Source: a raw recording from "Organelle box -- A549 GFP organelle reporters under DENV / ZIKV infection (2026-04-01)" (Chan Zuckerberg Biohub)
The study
Live human lung adenocarcinoma A549 cells, each well carrying one GFP-tagged organelle marker (SEC61B, TOMM20, EEA1 or CLTA), were filmed uninfected or after dengue or Zika virus was added, on a spinning-disk confocal.

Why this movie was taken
It is one uninfected control field (well A2) of the SEC61B set, which has 18 uninfected (A1, A2), 18 dengue (A3, A4) and 17 Zika (A5, A6) fields, collected to compare organelles over time. Nobody chose it for what it shows. Left: GFP-SEC61B, marking endoplasmic reticulum; a maximum projection that may not span the cells' whole depth, gamma 0.7, fixed contrast, brightest parts can saturate. Right: label-free phase of the same field, one plane, reconstructed from brightfield. 0.352 µm per pixel, so each panel is about 210 µm wide. Four frames, at 0, 6, 12 and 18 h after the first; no virus here. Cells can move, divide or detach unseen between frames. Bleaching, drift and focus are uncorrected; fields of one well may overlap. Virtual-stain nucleus and membrane channels are not shown.

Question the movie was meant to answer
Without virus, what do the ER reporter's pattern and brightness, and the cells' shape and number, do over 18 h, as a baseline for infected wells?

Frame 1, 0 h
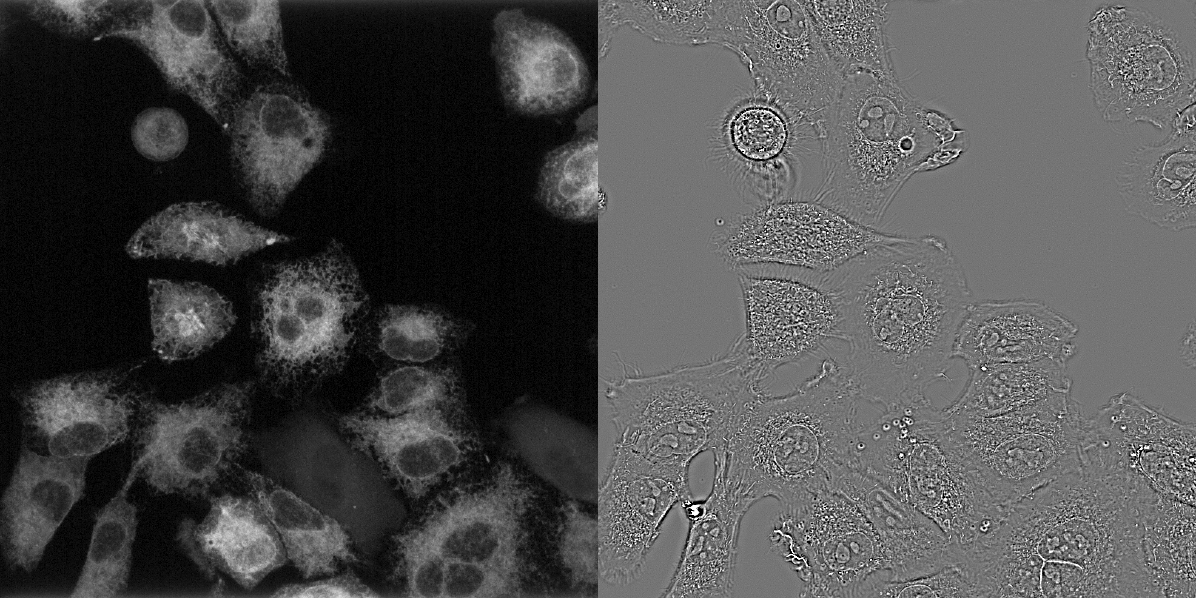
These A549 cells are a subconfluent epithelial sheet carrying GFP on SEC61B, a subunit of the ER's Sec61 translocon, through which new secretory and membrane proteins enter the ER. Because the ER is continuous with the nuclear envelope, the reporter traces both: it packs densely around the nucleus, loosens into a lacy tubular network toward the spread edges, and outlines dark nuclei with a thin rim. In other work, dengue and Zika remodel this membrane, and flaviviruses can gather it into dense perinuclear replication compartments [PMC10754076], so these uninfected cells show how much the ER varies without virus.

Most cells are flat and attached, with nucleoli visible in phase and open substrate left to spread into. The population is already uneven. A central cell holds at least two nuclear profiles within one ER network, as does one at the lower edge, so multinucleate or lobed nuclei occur here without infection. Two neighbouring cells, joined by retraction fibres across the gap between them, concentrate reporter in a bright central tangle. Neither shows a nuclear void in the ER or an outline or nucleoli in phase, so the nucleus is either hidden in a contracted, thickened cell or being reorganised before division. A bright ER centre alone is therefore no sign of virus. Two others carry only faint, diffuse signal, probably from weak or lost reporter expression. One cell has rounded up to about 20 µm across, still tethered by fine radiating retraction fibres. Cells leave such fibres both when entering mitosis and when detaching [PMC10165398], so a single frame cannot decide.

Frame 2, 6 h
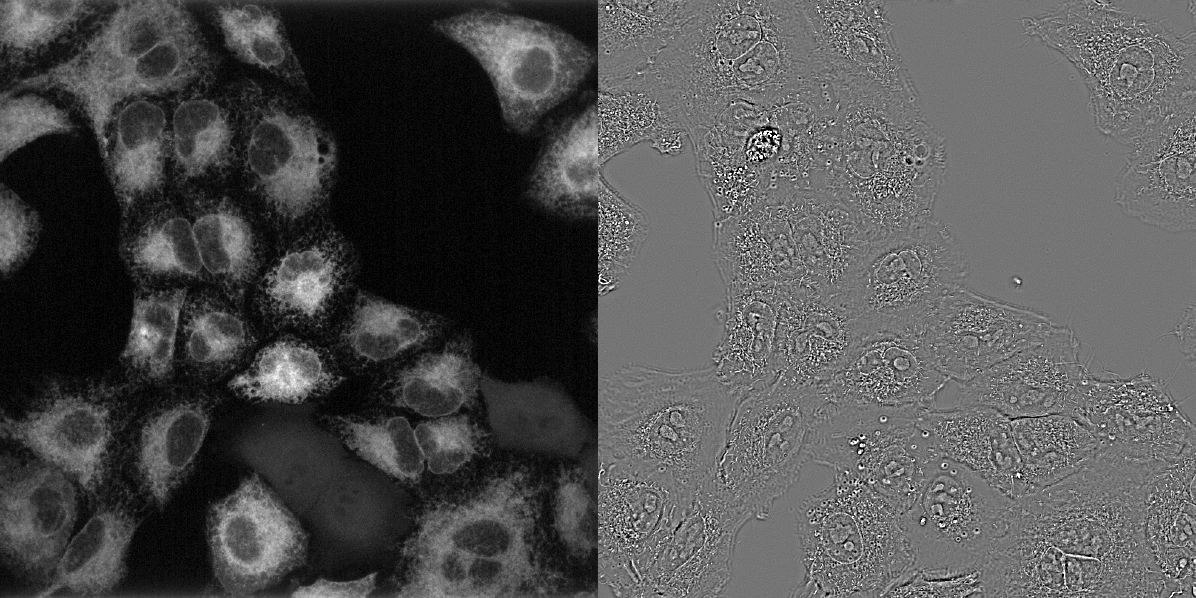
The population has grown more crowded, with cells and their margins now covering about 78% of the field instead of 68%, most likely by division plus cells moving in at the left edge. Where the two cells with central ER tangles lay, there are now two pairs of smaller cells, and the broad multinucleate cell's place is taken by two compact, brighter cells. No division was caught, but the paired nuclei abutting with ER packed on their outer sides suggest daughters, as does a new pair farther right. One of the two faint cells has also apparently divided: its single nucleus is replaced by two sets of nucleoli in two equally faint cells meeting at a boundary. Several presumed daughters have lobed or split nuclei, perhaps from imperfect mitosis, so such nuclei arise without virus.

The tangled cells may therefore have been preparing for mitosis.

The rounded cell probably divided too, since two spread cells lie side by side on its site, with nuclei facing each other and ER gathered to one side of each. In other work, daughters respread along the retraction fibres into their mother's footprint [PMC7614879]. A refractile body about 12 µm across, without distinct reporter signal, lies over the pair, so death of the rounded cell and entry of neighbours is not excluded.

ER brightens mainly beside nuclei in compact cells, while lacy edges persist; averaged over the reporter-positive area, brightness is essentially unchanged, so this is local packing more than a general rise. Both presumed daughters of the faint cell remain faint, favouring stable, inherited low expression.

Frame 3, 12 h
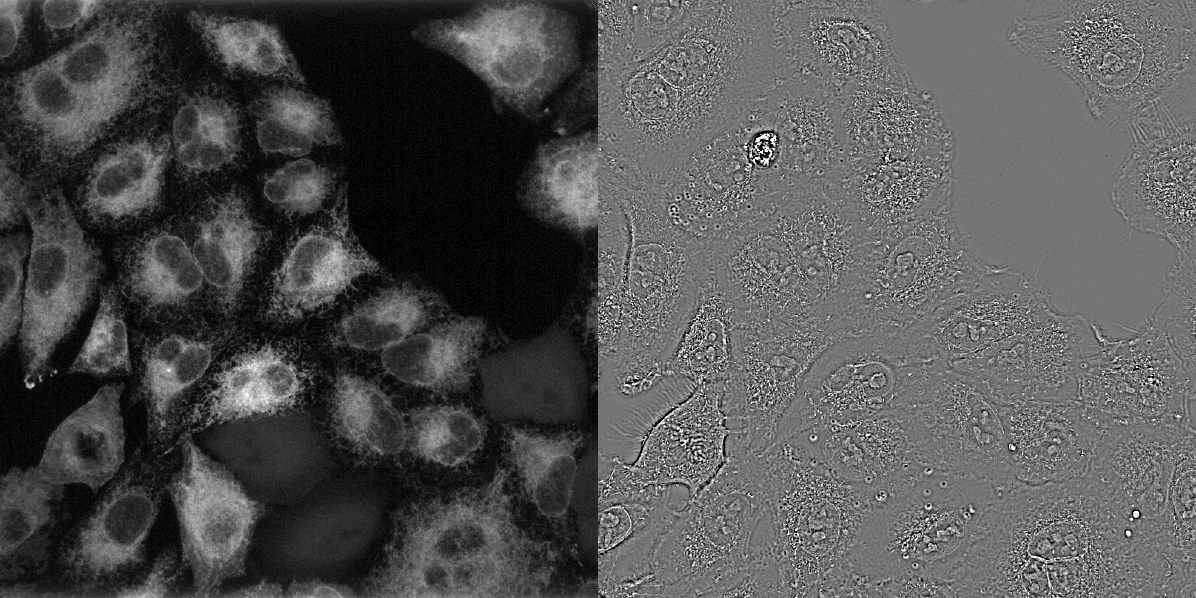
The population keeps filling open substrate by migration and probably division, so that cells now cover about 88% of the field. The vacuole-bearing cell at the sheet's upper right margin has been replaced by two smaller, neighbouring cells, probably daughters. Elongated cells now occupy much of the left gap; one has bright reporter-positive beads at its narrow tip, perhaps ER-containing membrane left by a retracting end, although two frames do not show which way it moved.

Near that gap, a previously flat cell has contracted and bears retraction fibres, probably because it is in early mitosis. Its ER is excluded from an irregular dark centre without a clear nuclear rim, and the usual nuclear outline and nucleoli are gone in phase, as when the envelope breaks down and condensed chromosomes and spindle occupy the middle. Without a chromatin marker, simple retraction remains possible.

The two brightest compact cells have flattened: one now looks ordinary, the other shows a wider lacy network around a lobed or double nucleus. This suggests that cell thickness contributes to apparent ER brightness. One presumed daughter pair has separated, while another still abuts. The faint cells stay faint, and the refractile body persists almost in place without clear reporter signal, favouring dead remains over a living rounded cell.

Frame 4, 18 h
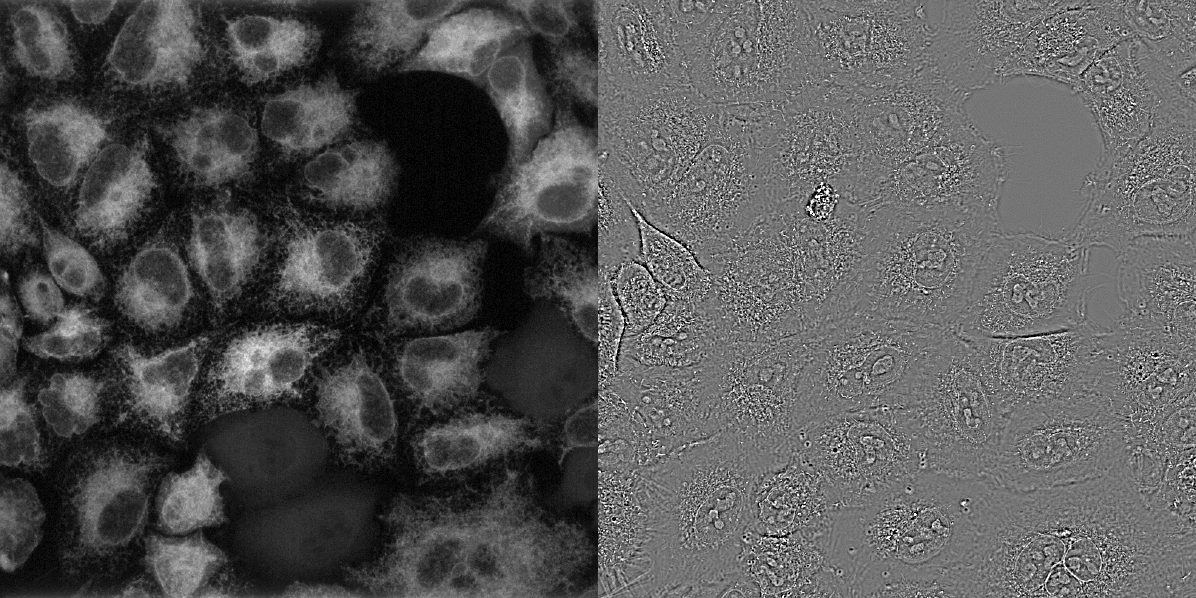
The sheet is closing its remaining gaps and now covers about 97% of the field: cells from both sides have advanced over the upper right opening, leaving an oval space and a small slit below it. The abutting pair at its lower margin has spread, so their nuclei lie farther apart while the cells still meet along a sharp border. One has a deeply indented nucleus, so irregular nuclei persist in well-attached, uninfected cells.

Near the lower faint cells, two small, bright neighbours replace a single tapered cell, probably its daughters. Several compact cells now crowd the former left gap. No cell there is still contracted around an ER-free centre; instead two flat cells with deeply lobed, clearly rimmed nuclei lie within about 30 µm of that place. They may be its daughters, with nuclear envelopes rebuilt around unevenly gathered chromosomes, but movement over six hours leaves the link unproven.

The brightest cell stays bright although flat, with lacy ER around two nuclear profiles; thickness alone therefore cannot explain its signal, and higher expression probably contributes. Faint cells remain faint. The refractile body has shifted roughly 28 µm and looks rougher, consistent with loose dead remains carried by moving cells.

Across 18 h, crowding and cell shape vary markedly, while average reporter brightness within the cells hardly changes and most cells retain perinuclear ER and a lacy periphery: the baseline for infected wells.

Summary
A549 cells maintain one continuous ER, from nuclear envelope to peripheral tubules, while they migrate and grow into a sheet. SEC61B reports this membrane as dense perinuclear ER, nuclear rims and a lacy edge. At 0 h the cells were subconfluent, covering about 68% of the field, and two lacked clear nuclear voids around bright ER tangles. By 6 h pairs of smaller cells stood in their places, two compact, bright cells replaced a multinucleate neighbour, and a faint cell had become two. The rounded, reporter-positive cell of 0 h probably divided as well, because a facing pair occupied its site; the refractile body seen there from 6 h leaves death possible. More apparent daughters appeared at 12 h, when cells also filled the left gap and one contracted cell, with ER excluded from a rimless centre, was probably in early mitosis. By 18 h cells from both sides had nearly closed the upper right opening and coverage reached about 97%. Division probably supplied many of these cells, although no cell was caught splitting and others entered from outside the field. Cells flattened and compacted repeatedly, yet most rebuilt or retained the same ER arrangement.

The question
The movie answers it in part. All four frames show perinuclear ER with a lacy periphery in most cells; this is the clearest baseline. Brightness varied strongly between cells: compact cells were bright at 6 h, one stayed bright after flattening, and a few remained faint. Averaged over the reporter-positive area it stayed within about 5% across 18 h, with almost no saturation, and in three other uninfected fields it changed by less than 10%. A dengue field of the same set instead gained compact, saturating perinuclear patches by 12 h. Uncorrected bleaching or focus could still hide a slow change in expression. By eye, visible cells, including those cut by the edges, rose from about 25 at 0 h to the low-to-mid 40s at 18 h, by division and entry together. Shapes shifted from spread and isolated towards crowded, with lobed or multiple nuclei throughout. Four frames of one field cannot give division or death rates.

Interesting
1. Faint cells lack a resolved ER network; their haze also fills the nucleus, leaving nucleoli darker. One faint cell at 0 h is succeeded by two equally faint neighbours by 6 h, still faint at 18 h. Low or absent expression may be inherited, with the remaining haze being autofluorescence or free GFP. I am moderately confident. Frequent imaging, an untransfected control and anti-SEC61B and anti-GFP staining would test this.

2. The large multinucleate cell at the lower right stays spread, with several nuclear profiles and no visible sign of division, while neighbours apparently divide. It may be polyploid and arrested, or simply cycling slowly; two cells overlapping is less likely. Persistence is fairly certain, arrest is not. A cell-cycle reporter, DNA-content staining and longer filming would tell.

3. Both cells with central ER tangles at 0 h give way to pairs by 6 h. Phase shows no nucleus in them either, so the tangle could be an ER state preceding division, or a contracted cell with its nucleus hidden under ER. It differs from the probably mitotic cell at 12 h, whose ER leaves the centre empty. Confidence is low, with two cases and a six-hour gap. Imaging every few minutes in three dimensions with a histone marker would decide.

